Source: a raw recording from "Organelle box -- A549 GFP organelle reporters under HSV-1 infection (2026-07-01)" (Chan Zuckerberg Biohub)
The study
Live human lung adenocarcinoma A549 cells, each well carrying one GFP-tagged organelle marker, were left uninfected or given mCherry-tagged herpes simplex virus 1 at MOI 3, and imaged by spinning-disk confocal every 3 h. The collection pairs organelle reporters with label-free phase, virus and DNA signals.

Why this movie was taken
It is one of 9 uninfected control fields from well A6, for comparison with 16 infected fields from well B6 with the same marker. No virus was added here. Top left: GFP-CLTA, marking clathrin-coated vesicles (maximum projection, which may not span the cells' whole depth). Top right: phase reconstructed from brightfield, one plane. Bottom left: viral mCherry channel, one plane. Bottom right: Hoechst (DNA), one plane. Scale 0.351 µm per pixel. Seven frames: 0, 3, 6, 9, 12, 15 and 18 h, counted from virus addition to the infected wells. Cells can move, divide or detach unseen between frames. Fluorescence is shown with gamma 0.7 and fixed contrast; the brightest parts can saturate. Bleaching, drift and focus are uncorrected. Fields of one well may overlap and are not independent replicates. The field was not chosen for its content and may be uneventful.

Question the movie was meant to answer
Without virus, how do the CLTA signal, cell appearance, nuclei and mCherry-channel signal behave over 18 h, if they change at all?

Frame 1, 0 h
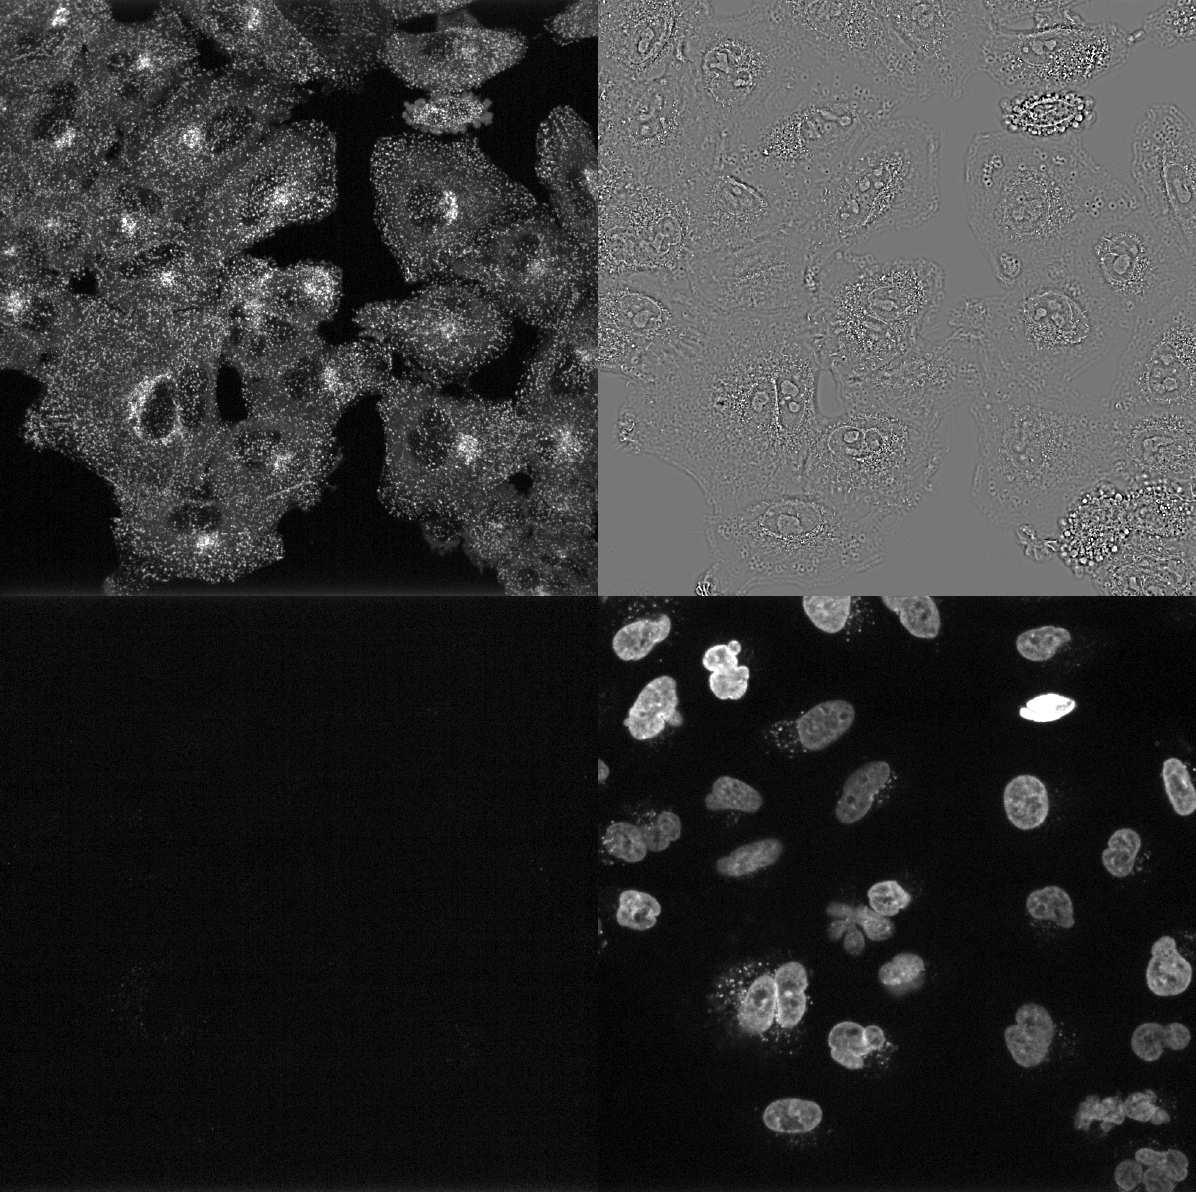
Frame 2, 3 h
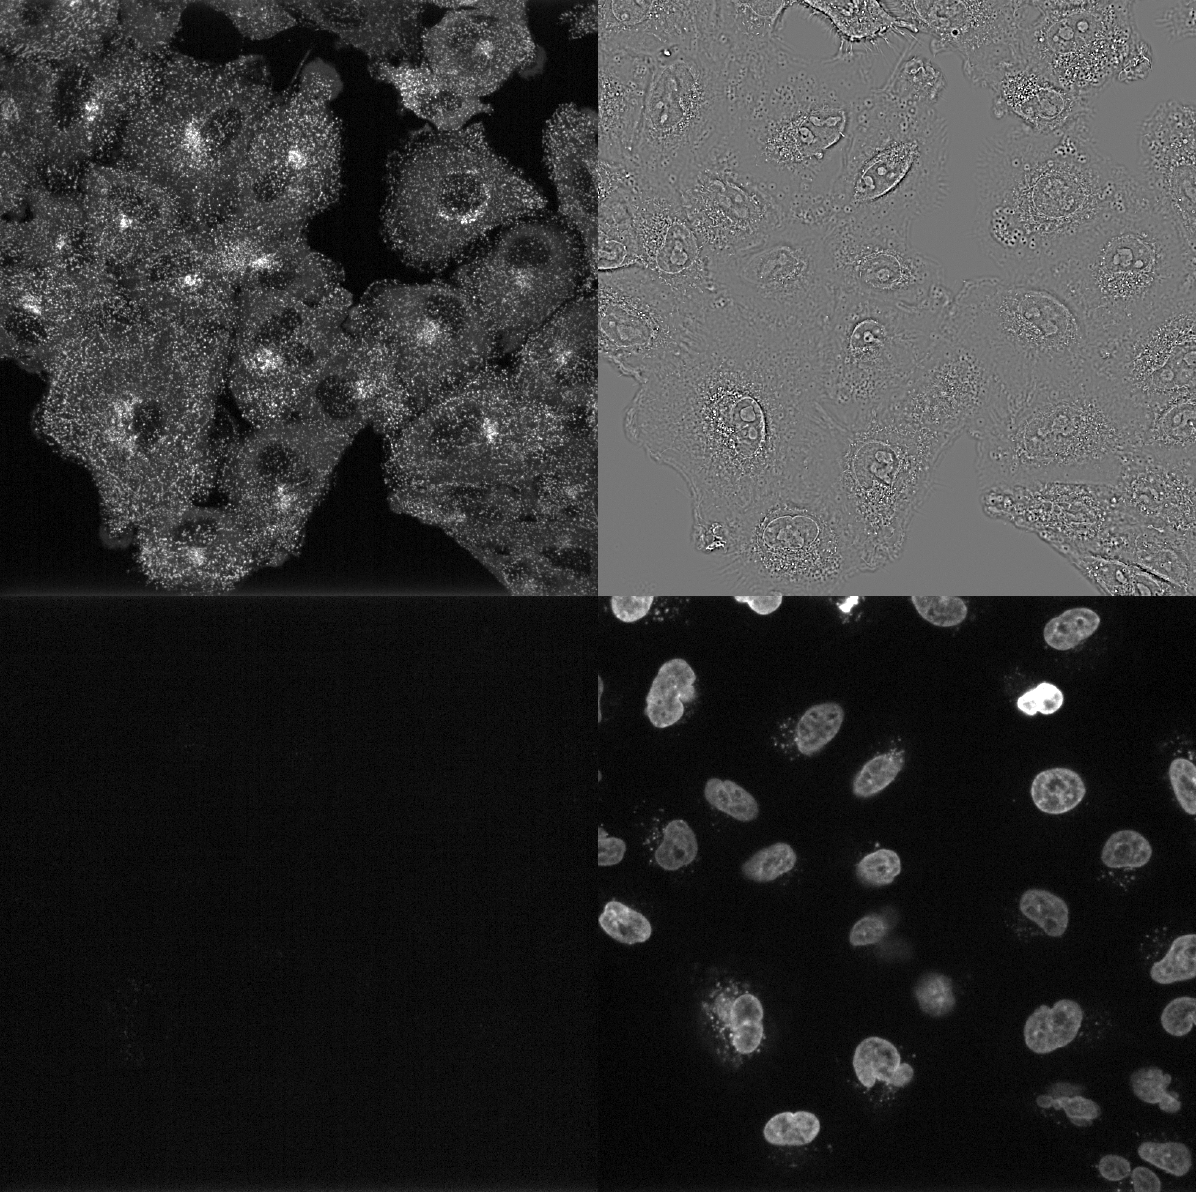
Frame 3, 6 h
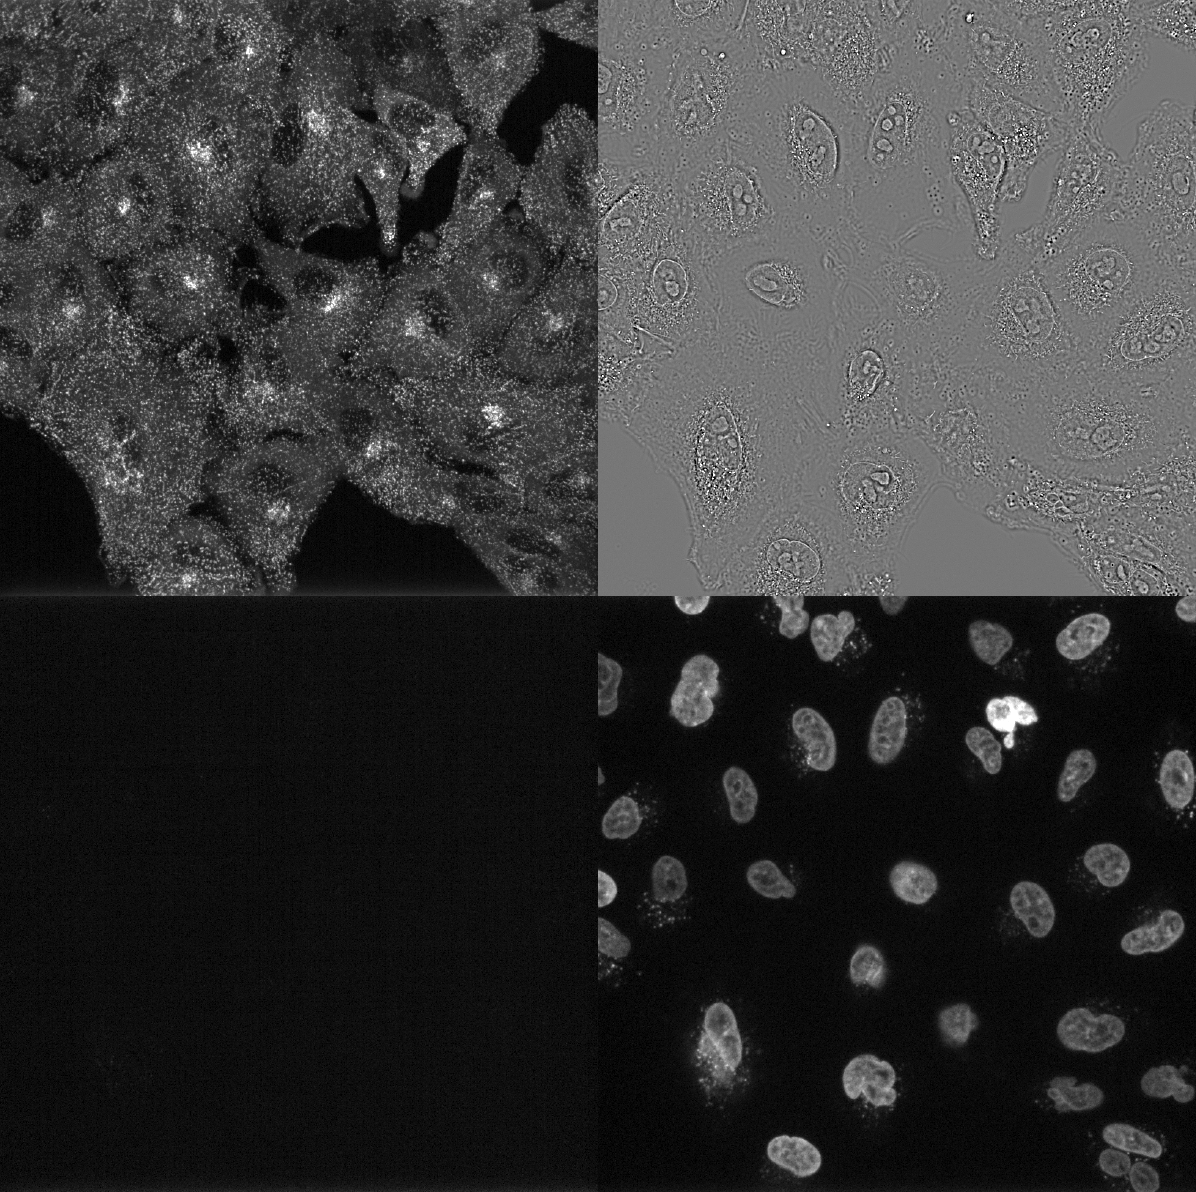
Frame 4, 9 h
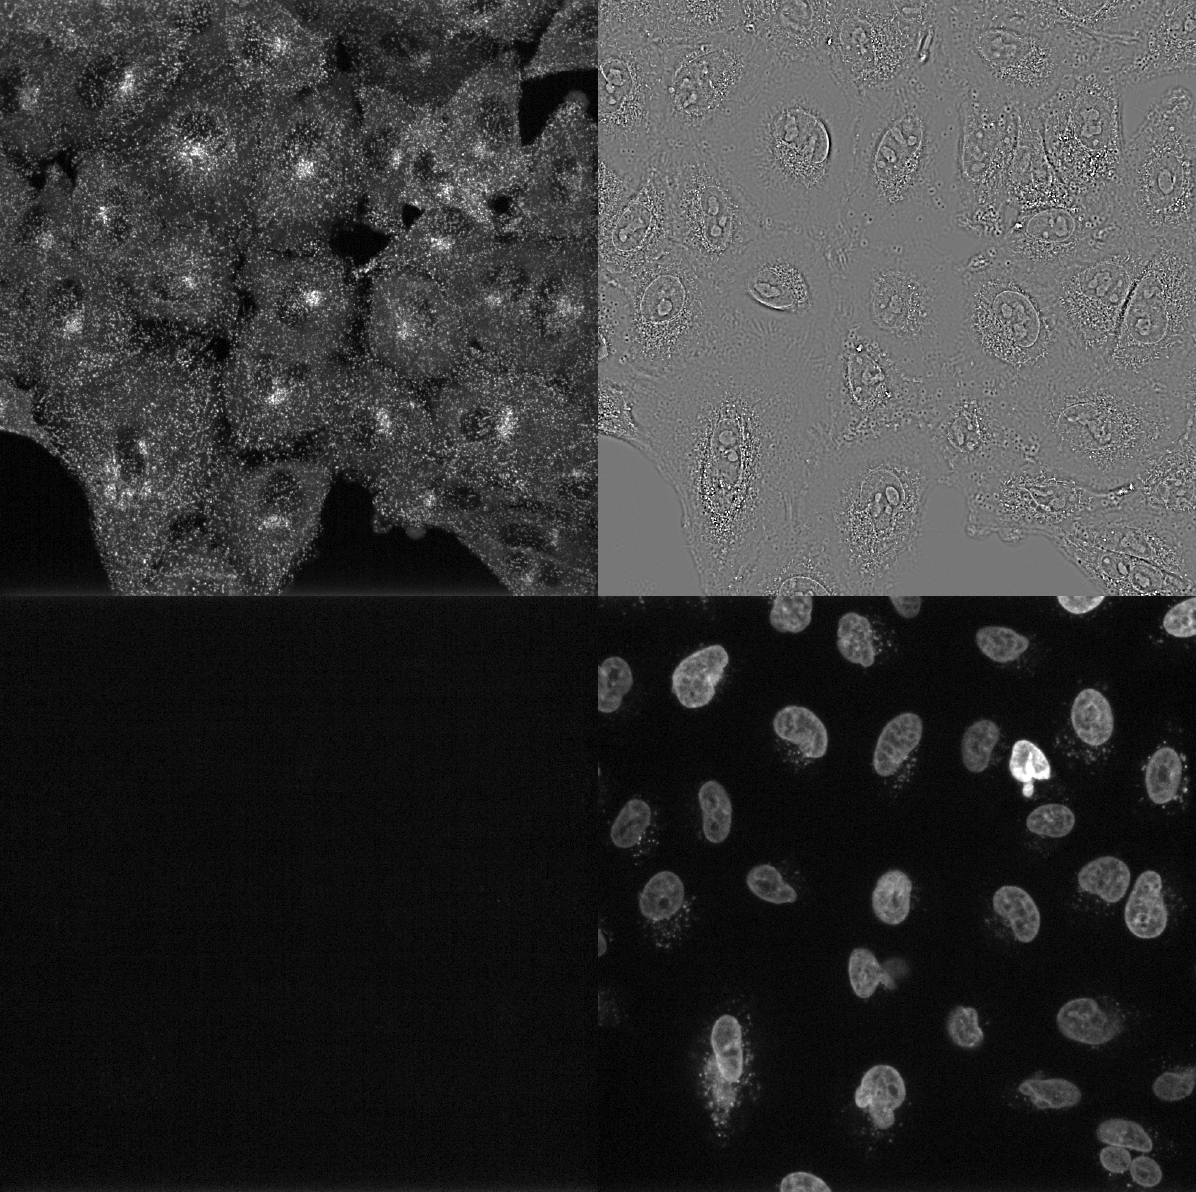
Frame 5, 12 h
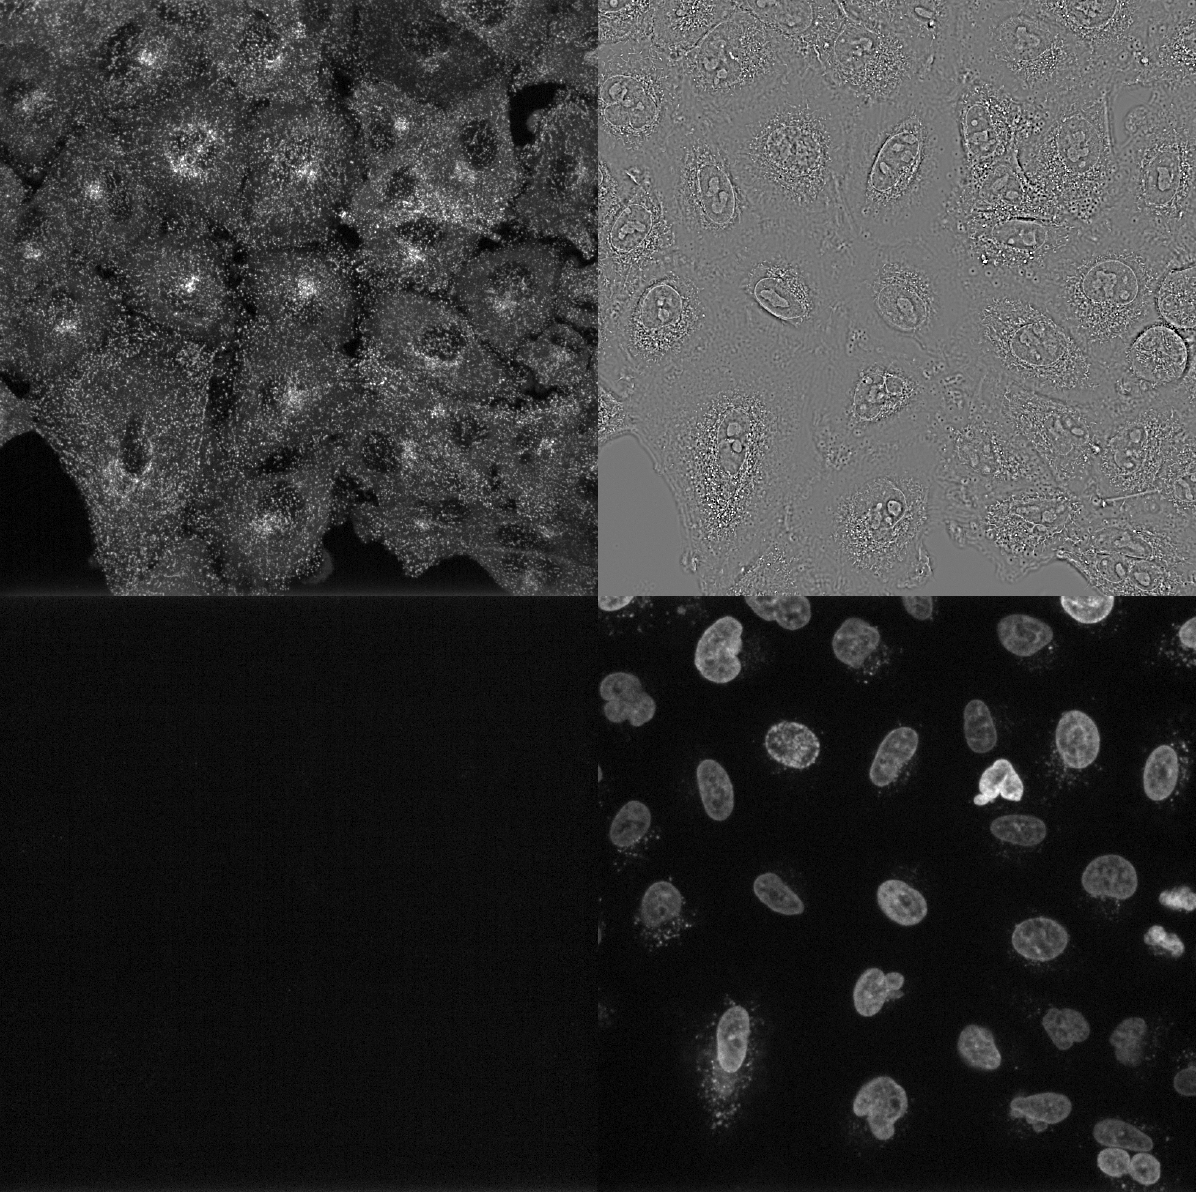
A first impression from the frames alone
A cell with very bright DNA re-spreads and keeps a lobed, budded nucleus for 18 h. Seen: a contracted cell with compact, saturated DNA at 0 h spreads by 3-6 h. A nucleus much brighter than its neighbours then persists, lobed, with a stalked bud from 6 h that is still attached or close by at 18 h. Established: apoptotic cells usually fragment or detach within hours, and mitosis in these cells normally ends well inside 3 h. Inference: the cell survived failed division, premature condensation or reversed apoptotic contraction (anastasis). Alternatively, a hyperpermeable or efflux-poor cell may simply load more Hoechst. The DNA is locally dense and the bud never clearly separates or rejoins, so bud dynamics over hours are the unusual feature.

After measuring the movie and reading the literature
Shrunken bright-nucleus cell recovers, keeps budded nucleus
In an uninfected culture, one shrunken, blistering cell with a very brightly stained nucleus flattened out again within 3-6 hours and was still there at 18 hours with a small stalked nuclear bud; similar recoveries, bright nuclei and buds are seen in neighbouring control fields, and why this cell shrank or stained so strongly was not tested.

The tests that would decide the cause cannot be run here: caspase or annexin, an efflux blocker or second DNA dye, Z-stacks of DNA, and frames before 0 h. What follows is morphology.

A cell that shrinks, blisters and shows dense bright DNA usually looks like a dying cell. In this uninfected A549 field one such cell (n = 1) recovers. At 0 h it is ringed with blebs in single-plane phase and CLTA, with a 138 µm², mostly saturated nucleus. At 3 h the blebs are nearly gone and nucleolus-like holes are visible; at 6 h it is spread with a perinuclear clathrin focus. The nucleus reaches 199 µm² by 18 h. No nucleus within 53 µm approaches its brightness in 7 of 7 frames. A necked bud is visible in all five frames from 6 h and not at 3 h, though one Hoechst plane could miss it.

It is not a metaphase or anaphase plate (measured plates 42-63 µm²); a division or failed division just before 0 h remains possible.

The recovery is not unique. Over four control fields, all four strong phase-texture regions at 0 h (the target, a pair at the lower right, a cell in A6_0, a pair in A6_7) are spread or flattened at 3 h, when no region of that size remains. Such regions return later, some at mitoses, so handling is only a suggested cause.

Is the bright DNA part of the collapse? The evidence is mixed. For a separate, lasting dye load: the ratio to the field stays 3.2-4.4 while the nucleus expands; two of the four episodes have dim nuclei; and one A6_6 nucleus stays 3.7-4.5x in a cell that was narrow but not blebbed. Against: the other two episodes are both bright and blebbed, and in the A6_7 pair the ratio falls from about 3.3 to 1.5-2.2 by 15 h. A549 is known to vary in ABCG2-linked Hoechst staining (PMC5113006); applying this here is inference.

Buds and lobes are common: 28 of 65 objects at 0 h in four fields have solidity below 0.93, including some touching nuclei, and one A6_7 nucleus has a polar tail or bud in all seven frames. Blebbing without apoptosis can accompany stalked buds (PMC3206950), but here the bud appears after blebbing subsided.

Recovery from blebbing and nuclear condensation is published in stressed cells (PMC10329692) and as anastasis (PMC6170572). Here anastasis is about 12%. I favour, at about 55%, a survivable contraction in a strongly staining cell with an irregular nucleus. There is no source paper.

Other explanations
Linked version: the stressed or blebbing cell admits or retains more Hoechst. About 15%. For: 2 of 4 episodes at 0 h are bright; A6_7 pair brightness declines after recovery. Against: 2 of 4 are dim; one unblebbed nucleus is equally bright.
Failed or recent division before 0 h. About 13%. For: rounding with blebs, two-lobed nucleus; the A6_7 and lower-right cases are adjacent pairs that could be sisters. Against: no sister of the target seen; nuclear area at 0 h 138 µm² against 42-63 per mitotic plate (a telophase or early G1 nucleus is not excluded by this); brightness persists 18 h.
Reversed apoptosis (anastasis). About 12%. For: shrinkage, blebbing, compact bright nucleus, recovery, later bud. Against: no fragmentation, no known stimulus, brightness persists; no caspase, annexin or cytochrome c readout, so untested.
Extra DNA (polyploidy). About 3%. For: at 18 h larger smooth nuclei are brighter (Spearman 0.67, n = 54; at 0 h 0.30, p = 0.08, n = 37). Against: target is bright without being large.
Artefact or mistaken identity. About 2%; see the track.

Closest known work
Nearest: PMC10329692 (opened in passages): stressed SH-SY5Y, PC12, HT22 and Neuro-2a cells recover from shrinkage, blebbing and nuclear condensation after ethanol removal. Same: morphology and recovery. Differs: induced stress, no persistent brightness or bud in the passages read.
PMC3206950 (opened in passages): in COLO 320DM, blebbing, including serum-induced blebbing unrelated to apoptosis, coincides with stalked nuclear buds. Differs: minutes, bud inside a large bleb, lamin data.
PMC6170572 (opened in passages): anastasis review; recovered cells have more micronuclei. Differs: death stimulus and caspase evidence.
PMC5113006 (opened in passages): dynamic A549 side population, about 18-20%. Differs: flow cytometry, no tracking.
PMC2851613 (opened in passages): HeLa nuclear buds form from bridges or in interphase. Differs: mostly replication stress.
Left as new: only this instance, in A549 without applied stress, followed for 18 h.

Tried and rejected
Corrected on re-check: I first treated the A6_7 bright pair as never collapsed and lastingly bright. A check shows retracted, bleb-edged cells at 0 h and a fall of ratio (3.27/3.44 at 0 h; 3.4/3.14 at 9 h; 2.9/2.04 at 12 h; 2.19/1.52 at 15 h; thresholds differ by frame; 18 h failed to segment), so it no longer supports separating brightness from collapse.
Mitotic plate at 0 h: rejected by area. Different cells in successive frames: rejected. Integrated signal (743-1072 units) not used as DNA content: one plane, saturation. Automatic bud areas mix bud and lobes, so bud presence rests on images. A6_6 9-h mask (75 µm²) was clipped at the field edge or fitting window; 18 h (108 µm²) may be too. Phase-texture detector is not specific to blebs (it also fires on mitoses, granular and infected cells) and its output was cut off for later infected frames; used only for the A6 0-h and 3-h comparison. Smooth-nucleus filter in a check excludes some lobed or touching nuclei.
Projection and display: CLTA is a maximum projection, but the blebs are also in single-plane phase; Hoechst is one plane, so focus or tilt could hide a bud at 0-3 h or change lobe shape; clipping hides 0-6 h brightness and texture but not the 12-18 h excess. No averaging; 3-h gaps hide the transitions.

